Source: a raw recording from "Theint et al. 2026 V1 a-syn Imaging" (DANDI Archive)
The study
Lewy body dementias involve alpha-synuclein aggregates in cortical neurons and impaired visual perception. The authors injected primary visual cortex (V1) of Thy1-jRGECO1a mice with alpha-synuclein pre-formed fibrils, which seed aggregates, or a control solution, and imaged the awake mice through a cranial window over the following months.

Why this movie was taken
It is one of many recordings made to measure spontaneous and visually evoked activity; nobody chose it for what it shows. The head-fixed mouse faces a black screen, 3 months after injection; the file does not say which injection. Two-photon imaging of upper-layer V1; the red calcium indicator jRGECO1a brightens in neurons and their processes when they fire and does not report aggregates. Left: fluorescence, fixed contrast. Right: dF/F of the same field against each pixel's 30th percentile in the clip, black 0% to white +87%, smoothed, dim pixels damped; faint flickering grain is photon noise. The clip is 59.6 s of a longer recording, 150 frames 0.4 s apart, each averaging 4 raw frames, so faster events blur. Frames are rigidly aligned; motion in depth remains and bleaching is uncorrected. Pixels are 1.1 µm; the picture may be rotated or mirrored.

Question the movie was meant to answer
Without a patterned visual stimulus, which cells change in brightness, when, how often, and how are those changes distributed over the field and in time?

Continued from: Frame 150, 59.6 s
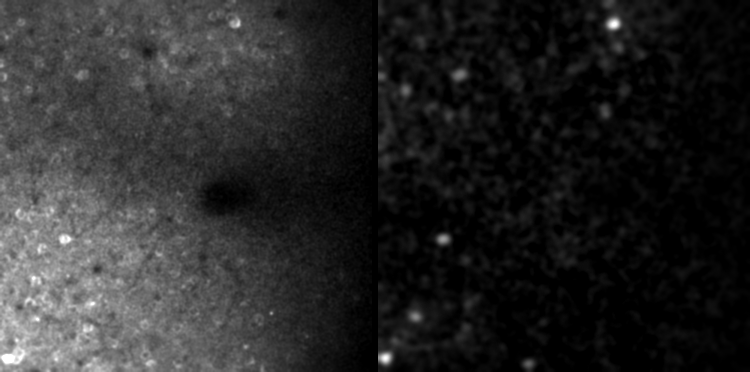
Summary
Upper-layer V1 neurons fire in brief bursts. Calcium enters as they spike, jRGECO1a brightens, and the signal fades as calcium is cleared, with a half-decay of 110 to 180 ms in visual cortex of this kind of mouse (PMC6181368). The neuropil signal pools many axons and dendrites, so it tracks shared activity more than single cells.

Over this minute, activity was sparse and rotating: typically about two somata stood out in a frame, with a maximum of about twelve at 3.2 s, and most faded within about a second. Several neurons burst repeatedly: one below the oval (16.4, 22.8, 23.6, 24.8–25.2, 32.0, 49.2 s), one in the lower left (6.4, 17.2, 45.2, 48.4–49.2, 50.4–50.8, 58.8 s) and one at the upper edge (6.4, 29.2, 41.6, 59.6 s). The field was quietest near 15.6, 27.6, 36.4 and 51.2–53.6 s.

The neuropil rose broadly, by 10 to 22%, around 1.2, 3.2, 12.8, 16.0–17.6, 22.4, 23.6–25.2, 28.8, 32.0, 48.4 and 54.0 s. Shared drive could explain this, but the plane often changed too. The minute ended in sparse firing.

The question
Partly answered. Without patterned input, scattered somata across the brighter tissue brighten, usually a few at a time. Roughly 90 sites rose by more than 40% above the field; over half did so more than once. Active cells occur in the upper, middle and lower field without a visible travelling wave, and most lie on the brighter side. More somata are active when the neuropil is high (correlation about 0.6), and broad rises recur irregularly, seconds apart.

The best evidence of firing is cells whose bodies stay visible between peaks, such as the neuron below the oval at 22.8–25.2 s and the lower-left neuron at 48.4–50.8 s. A different lower-left soma, saturated at 3.2 and 40.0 s and bright at 54.0 s, is weaker evidence, because the same ring pattern returns each time. Event rates and synchrony remain uncertain, and the dim tissue beyond the oval cannot be judged. Nothing here shows an effect of alpha-synuclein.

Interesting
1. The brain seems to return to one depth: ring patterns at 3.2, 40.0 and 54.0 s resemble each other, and one lower-left soma is bright each time. I am fairly sure of the recurrence, but not of how much firing accompanied it. Running in darkness had little overall effect on baseline activity of V1 pyramidal cells elsewhere (PMC5946730), so movement need not mean recruitment. Recording running and pupil size, with a calcium-insensitive reference fluorophore, would separate these.

2. Adjacent somata sometimes rise together (1.6–2.0, 17.2, 53.6, 54.4 s). They could share local input or be connected. Confidence is low: there are few events, and a pair can enter focus together. Longer volumetric recordings with correlation against distance, tested against time-shuffled data, would show whether neighbours exceed chance; paired recordings could test connections.

3. Some neurons fire in several bouts seconds or less apart: the lower-left cell saturated until 49.2 s, was nearly at baseline at 50.0 s and strong again at 50.4 s. Renewed spiking is likelier than slow calcium clearance, with moderate confidence because its body stayed in view. Cell-attached recording during faster imaging could confirm it; comparing fibril- and control-injected mice would test a link to pathology.

